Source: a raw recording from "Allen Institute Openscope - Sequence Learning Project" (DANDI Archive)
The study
Head-fixed mice on a running wheel passively watch three 2 s greyscale natural movie clips (A, B, C) while two-photon microscopy images four visual cortical areas at two depths each. Random-order sessions come before and after training sessions with the fixed order A-B-C. The project asks whether cortical neurons come to predict a learned sequence, and whether this is common to several areas.

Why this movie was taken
It is one excerpt of many, not chosen for its content. It comes from a training session (repeats 314-324 of 500, 31 min in; two earlier training sessions on record) of awake male mouse 686381, 132 days old, Cux2-CreERT2;Camk2a-tTA;Ai93. GCaMP6f in upper-layer excitatory neurons brightens when a cell fires. Field: primary visual cortex (V1), 169 µm deep, 1.2 µm pixels. Left: fluorescence. Right: same field as dF/F against each pixel's median in this clip, 0% (black) to +29% (white), so steady brightness does not show there; flickering speckle is noise. 142 frames cover 59.33 s (about 0.42 s each, 4 raw frames averaged), motion-corrected and smoothed. Clips run back to back: C is on at 0 s, then A from 0.8 s, B from 2.8 s, C from 4.8 s, repeating every 6 s. Recorded running is 0-1 cm/s, except 3 cm/s at 48-51 s.

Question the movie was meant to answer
Which cells in this V1 field change in brightness, when, and is there any relation to the clips or to running?

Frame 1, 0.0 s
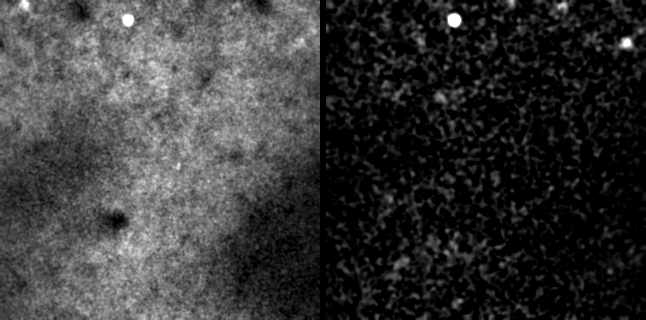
This is layer 2/3 of mouse V1, where excitatory pyramidal neurons receive visual drive from layer 4, along with recurrent and feedback input, and pass it to deeper layers and higher areas. Spikes let calcium into the soma, GCaMP6f binds it and brightens, and the signal outlasts the spikes by some hundreds of milliseconds, so each 0.42 s frame reports recent firing rather than single spikes. In other work, upper-layer neurons fire sparsely and selectively to natural movies, and locomotion often raises their gain. After many A-B-C repeats, the experiment asks whether cells have come to anticipate the next clip, or only respond to the current one.

Clip C is ending and the mouse is almost still. Most of the population is quiet: the fluorescence is a diffuse haze, probably mainly from densely packed dendrites and axons, with few distinct somata. Blood vessels, which carry no indicator, probably account for the small dark spots and the broad shadows. One compact soma near the upper edge is bright and well above its own median, so it has probably just fired. A smaller source near the upper right border is also raised, with fainter ones along the top edge. One frame cannot tie any of them to clip C.

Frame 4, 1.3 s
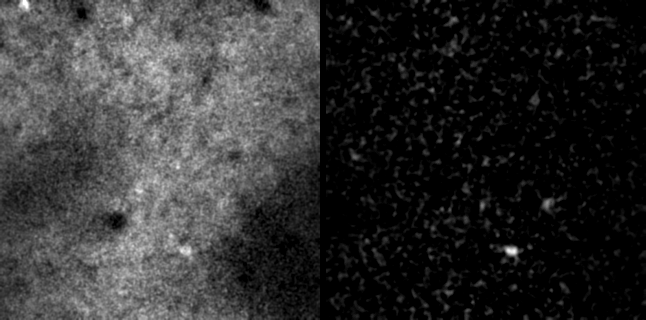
The activity passes from one sparse set of cells to another around the C-to-A change. The soma near the upper edge had fired by the first frame and still holds most of its GCaMP6f signal at 0.4 s, then falls to near its median by 0.8 s. A drop that steep within one frame fits pumps and exchangers clearing calcium, plus unbinding from the indicator, once spiking has stopped. The source near the upper right border fades sooner, by 0.4 s.

As clip A begins, a compact source, probably a soma, low in the field beside the broad shadow starts to brighten at 0.8 s and is clearly raised at 1.3 s, with a weaker one above it. This timing suits visual drive from A's first frames, but a response to the clip change, an anticipatory input or spontaneous firing would look the same on one pass. The surrounding neuropil shows no comparable rise, so the new activity is confined to few cells, with the mouse almost still.

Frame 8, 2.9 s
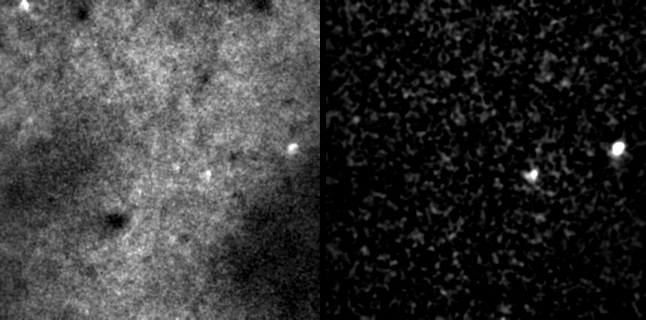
The field falls quiet midway through clip A, then a new small group of cells fires around the change from A to B. The low-field soma that rose early in A is back near its median by 1.7 s, and no source stands out at 1.7 or 2.1 s, so its response was a brief burst rather than firing sustained through the clip.

At 2.5 s a soma near the right border brightens strongly within one frame, as does a smaller source in the upper field. The smaller source is gone by 2.9 s, while the border soma stays high, from continued spiking or slow calcium clearance. A third, mid-field source appears only at 2.9 s, just after B begins.

The border soma's rise probably started in late A, so it could reflect A's final images or anticipation of B; with 0.42 s averaging, one pass cannot decide. The speckle is slightly denser at 2.5 and 2.9 s, perhaps from a weak neuropil rise. The mouse is almost still, so running is an unlikely trigger.

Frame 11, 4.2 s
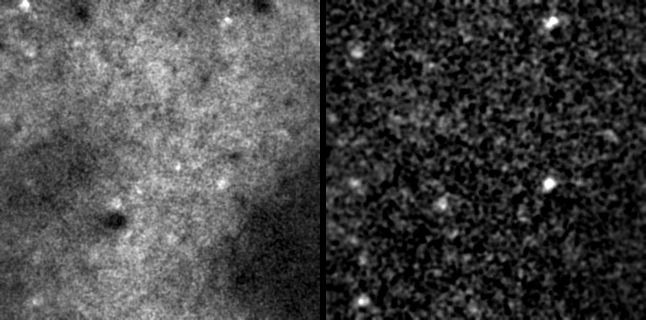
As clip B plays, firing passes through successive small groups of cells, then spreads to more at once. By 3.4 s the mid-field source is near its median and the border soma has fallen to about a quarter of its peak, so both fired briefly around B's onset. A soma low on the left is strongly raised at 3.4 s and nearly gone by 3.8 s. A cell beside the small dark vessel and a left-border source then rise; the vessel-side cell stays raised at 4.2 s, while another near the lower left corner strengthens. By 4.2 s further cells have joined near the top edge, at upper left and right of centre, the last a neighbour of the earlier mid-field source.

Different cells may be driven by different images in B, through their own receptive fields, but spontaneous firing would look similar on one pass. The background also steps up by about 4% from 3.4 to 4.2 s. Its rise is as large over the dark vessel shadow as over bright tissue, so scattered monitor light or out-of-focus fluorescence is likelier than local neuropil firing alone. With the mouse almost still, running is an unlikely cause.

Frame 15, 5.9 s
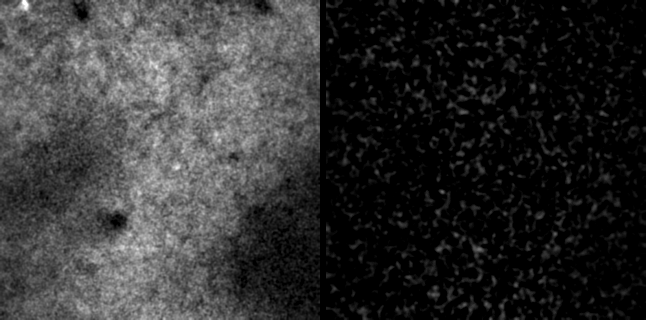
The group of cells that fired late in clip B falls silent together, and a different small set fires as clip C begins. By 4.6 s every soma raised at 4.2 s is back near its median, and the background drops with them. GCaMP6f can decay this fast once spiking stops. The fine structure of the tissue is unchanged across the drop, so a focus shift is unlikely; the even background and the somata probably fall for separate reasons.

A cell in the upper left is faintly raised at 4.6 s and still up at 5.0 s, when a left-hand soma fires strongly and another joins right of centre. At 5.5 s the left soma is fading and a soma about 50 µm from the small dark vessel brightens sharply, with a fainter one at the lower edge; by 5.9 s all are quiet.

This turnover would suit cells tuned to successive images in C, but repeated passes are needed to separate that from spontaneous firing. The mouse stays almost still.

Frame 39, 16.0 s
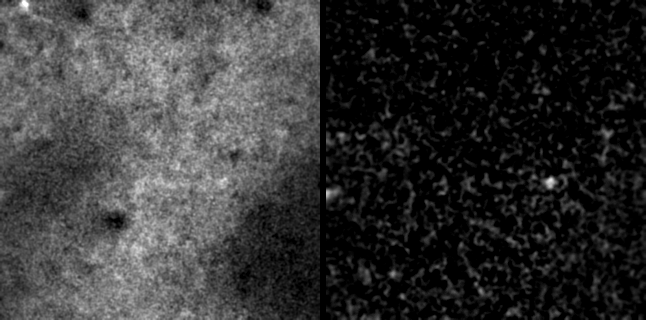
One soma right of centre, a little below the small dark vessel there, now fires at matching moments in clip B on a third successive pass: it is raised at 4.2, 10.1 and 16.0 s, each about 1.2-1.4 s into B. This is good evidence of clip-locked drive, probably from an image feature crossing its receptive field. A left-border source has also come up within B each time, near 3.8, 9.7 and 15.6-16.0 s.

Clip A's onset recruits the low-field soma and its neighbour again, at 7.2 and 13.0 s. Around the A-to-B change, the right-border soma is faintly raised in late A at 14.3 s, peaks at 14.7 s and is still high at 15.1 s, alongside the mid-field and low-left somata. All three lie where they fired around B's onset on the first pass. Only traces of the low-left soma remain at 16.0 s.

Other firing is less repeatable: four or so cells are active mid-C at 11.8 s, against none at the matching 5.9 s. The background rises within B on each pass, though for a shorter time and less strongly on the third, so it does follow clip phase. The mouse is almost still, so running is an unlikely cause.

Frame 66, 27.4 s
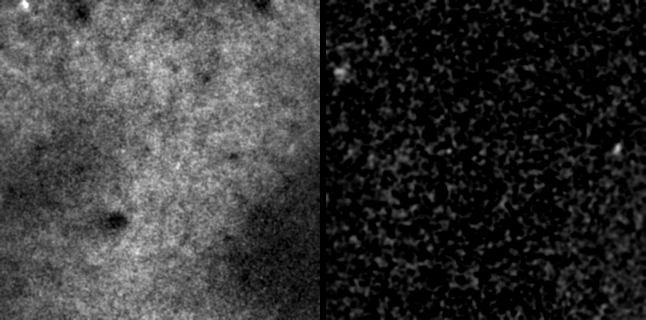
Clip-locked firing now looks more convincing, because different small sets of cells return at matching points in the sequence while the mouse stays almost still. At 22.3 s the soma right of centre fires strongly 1.5 s into B, its fourth pass in a row at nearly this phase. The low-field soma beside the broad shadow and its neighbour above are both strongly raised at 25.2 s, just after A begins, as they have been after every A onset since 1.3 s. The upper-edge soma that was bright at 0 s fires again in C, at 17.7 and 23.6 s.

The right-border soma peaks at 20.6 s, around B's onset, and is fading by 21.5 s; it rises again at 26.5 s, peaks at 26.9 s and is fading at 27.4 s. Its late-A rise, seen also at 2.5 s with the same upper-field source as now, argues against a pure response to B's images. A's final images could drive it, and the fixed order cannot separate that from anticipation.

Responses also vary: the low-left soma is strong at 21.5 s but absent at the matching 27.4 s, perhaps from trial-to-trial changes in excitability.

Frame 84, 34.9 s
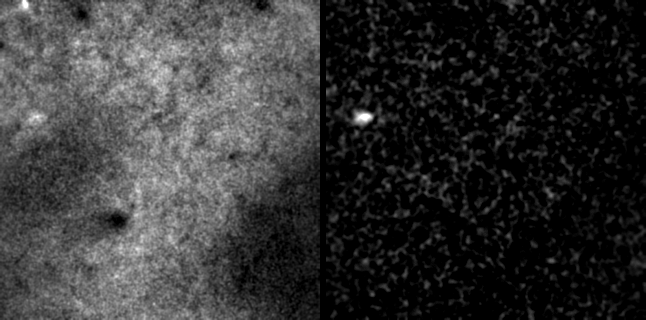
The population keeps handing activity between small sets of cells as the clips change, and groups tied to A, B and C all return. At 31.1 s, 0.3 s into A, the low-field soma beside the broad shadow fires with its weaker neighbour above, close to their usual phase. At 32.4 s, late in A, the upper-field source is up again, weakly, and the right-border soma follows at 32.8 s, at B's onset, with its smallest and latest burst so far. The border soma is therefore recruited on every pass, but its strength and timing vary.

The soma right of centre fires strongly at 28.2 s, 1.4 s into B, and again near 34.1 s, so it too keeps its place. In mid-C, at 29.9 s, an upper-left soma fires strongly. At 34.9 s, just as C begins, the left-hand soma brightens sharply, as it has early in every C since 5.0 s. C's first images, the end of B or anticipation could each drive it.

The background is low at 28.6 and 32.4 s, at the end of B and in late A, but high at 33.7 s in mid-B across the whole field. That repeats its earlier clip phase, which random focus shifts would not. Running stays near zero, so it is an unlikely driver.

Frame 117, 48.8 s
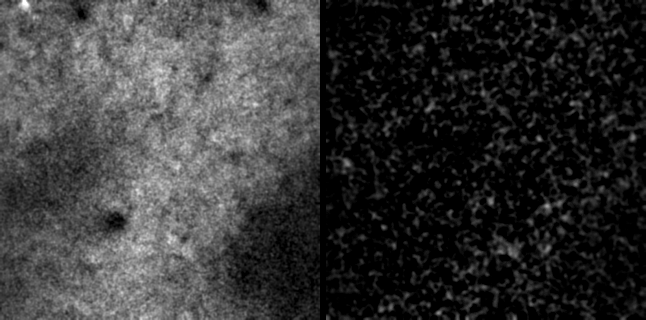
Several cells have now fired on most or all passes, so the clip sequence probably drives much of this activity. The low-field soma and its neighbour above are raised at 37.0 s and at 42.9-43.3 s, beginning 0.1 s into A, and both are faintly up again at 48.8 s. So early a rise suits A's first images, late C or anticipation. The right-border soma peaks at 44.6 s, around B's onset, and fades at 45.0 s as the mid-field source joins, the same order as on the first pass. The left-hand soma is already faintly raised at 46.7 s and strong at 47.1 s; with 0.42 s averaging, that does not establish firing before C.

Recruitment still varies: the soma right of centre is only faint late in B near 40.4 s, then strong at 46.3 s, 1.5 s into the next B. At 48.0 s, 1.2 s into C, two upper-left somata are raised, one of them the upper-edge cell that was bright at 0 s, at the same phase. The mouse starts running about then, but most earlier responses came at rest. By 48.8 s most cells are quiet; less than a second of slow running has not visibly recruited the population, which is too short to judge.

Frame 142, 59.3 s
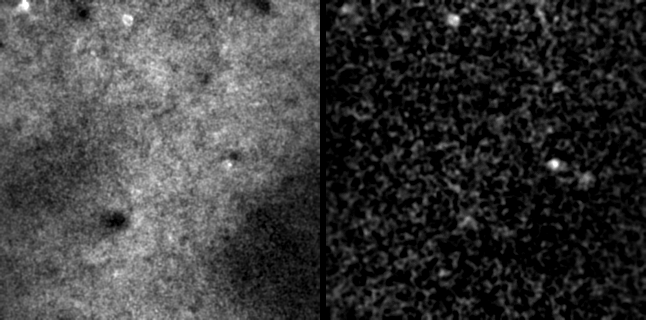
The sequence-locked cells are recruited again in near-familiar order, with the mouse back at rest. The A-onset pair fires at 49.2 s, during the run, and more weakly at 55.1 s, 0.3 s into A, then is quiet by 55.5 s. Late in A, at 56.4 s, the upper-field source fires 1.6 s into the clip, close to its phase at 2.5, 26.5 and 32.4 s. The border soma follows at 56.8 s, and the mid-field and low-left somata strongly at 57.2 s, 0.4 s into B. By 58.1 s the soma right of centre is moderately raised at its usual B phase.

An upper-edge soma fires at 53.4 and 59.3 s, 0.5-0.6 s into C both times; its dim centre fits GCaMP6f excluded from the nucleus. A soma beside the small vessel right of centre also fires at 59.3 s. It is a different cell from the one that fired in C at 5.5 s, and it has no clear earlier response, so it cannot yet be tied to the clip.

Sparse visual drive with variable recruitment best explains this. The fixed order still cannot separate drive from prediction, and one brief run is too little to test locomotion.

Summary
In this layer 2/3 field, visual drive and recurrent input probably make a few excitatory cells spike at a time; calcium enters, GCaMP6f brightens, then fades within about a second. Activity passes between small sets of cells in an order that repeats with the clips.

After each A onset, a low-field soma fires on all ten passes, usually with its neighbour above (weakly near 55.1 s). Late in A an upper-field source fires on nearly every pass. Around the A-to-B change, the right-border soma fires on all ten, followed by a mid-field source on most and a low-left soma on only some (strong at 3.4, 15.1-15.6, 21.5 and 57.2 s; absent near 27 and 33 s). A soma right of centre fires 1.2-1.6 s into every B, though barely near 40.4 s. Early in C a left-hand soma fires on all ten passes, and an upper-edge soma, bright at 0 and 59.3 s, on most. Other C responses, such as the somata at 5.5 and 59.3 s beside or near two different vessels, were seen once.

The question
Partly answered. Several cells are clearly tied to the clips, each with its own phase and with variable strength; similar sparse, well-timed episodes of variable gain are known from other V1 movie recordings [PMC8397750]. The right-border soma begins each burst between about 0.5 s before B and B's onset. Because it sometimes rises before B, B's images cannot be its only trigger. In a random-order recording of the same field five days later, a soma at the matching place fired at the end of all seven A clips, whether B, C or grey followed, and weakly or not at all to three B clips that followed grey. A's last images therefore probably suffice. A learned prediction cued by A could still look the same, and layer 2/3 activity at omitted stimuli has been reported after sequence training [PMC10849505]. Running is not needed, since most responses came at rest. The border soma's burst near 50.5 s and the A-onset pair at 49.2 s, during the run, are within their usual range, but one run cannot test modulation.

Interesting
The border soma's bursts are larger and longer on the first four passes (peaks about 58-79% above its median) than later (25-57%). The upper-edge, left-hand, right-of-centre and A-onset cells show no such decline, which speaks against a general fall in arousal or focus drift and suits adaptation or drifting excitability in that cell. I am moderately sure of the trend and unsure of the cause. Test: measure traces over all 500 repeats, with pupil size and a depth reference.

The background rises by a few per cent within B on every pass and again early in C, and dips in late A, a profile that recurs in an earlier training recording of this field. Its change is almost as large over the vessel shadows as over bright tissue, so monitor light reaching the detector or out-of-focus fluorescence is a likelier cause than local neuropil firing, and movement was negligible. A posteromedial recording in another mouse lacks this profile, so neither cause is settled. The timing is certain, the cause a guess. Test: record with the laser shuttered while the clips play.

A source in the upper left corner is bright in every frame shown above, with little dF/F change. It may be a cell with high GCaMP6f expression or disturbed calcium, or one firing steadily. The brightness is certain, the cause a guess. Test: a depth stack for nuclear filling, plus targeted recording.

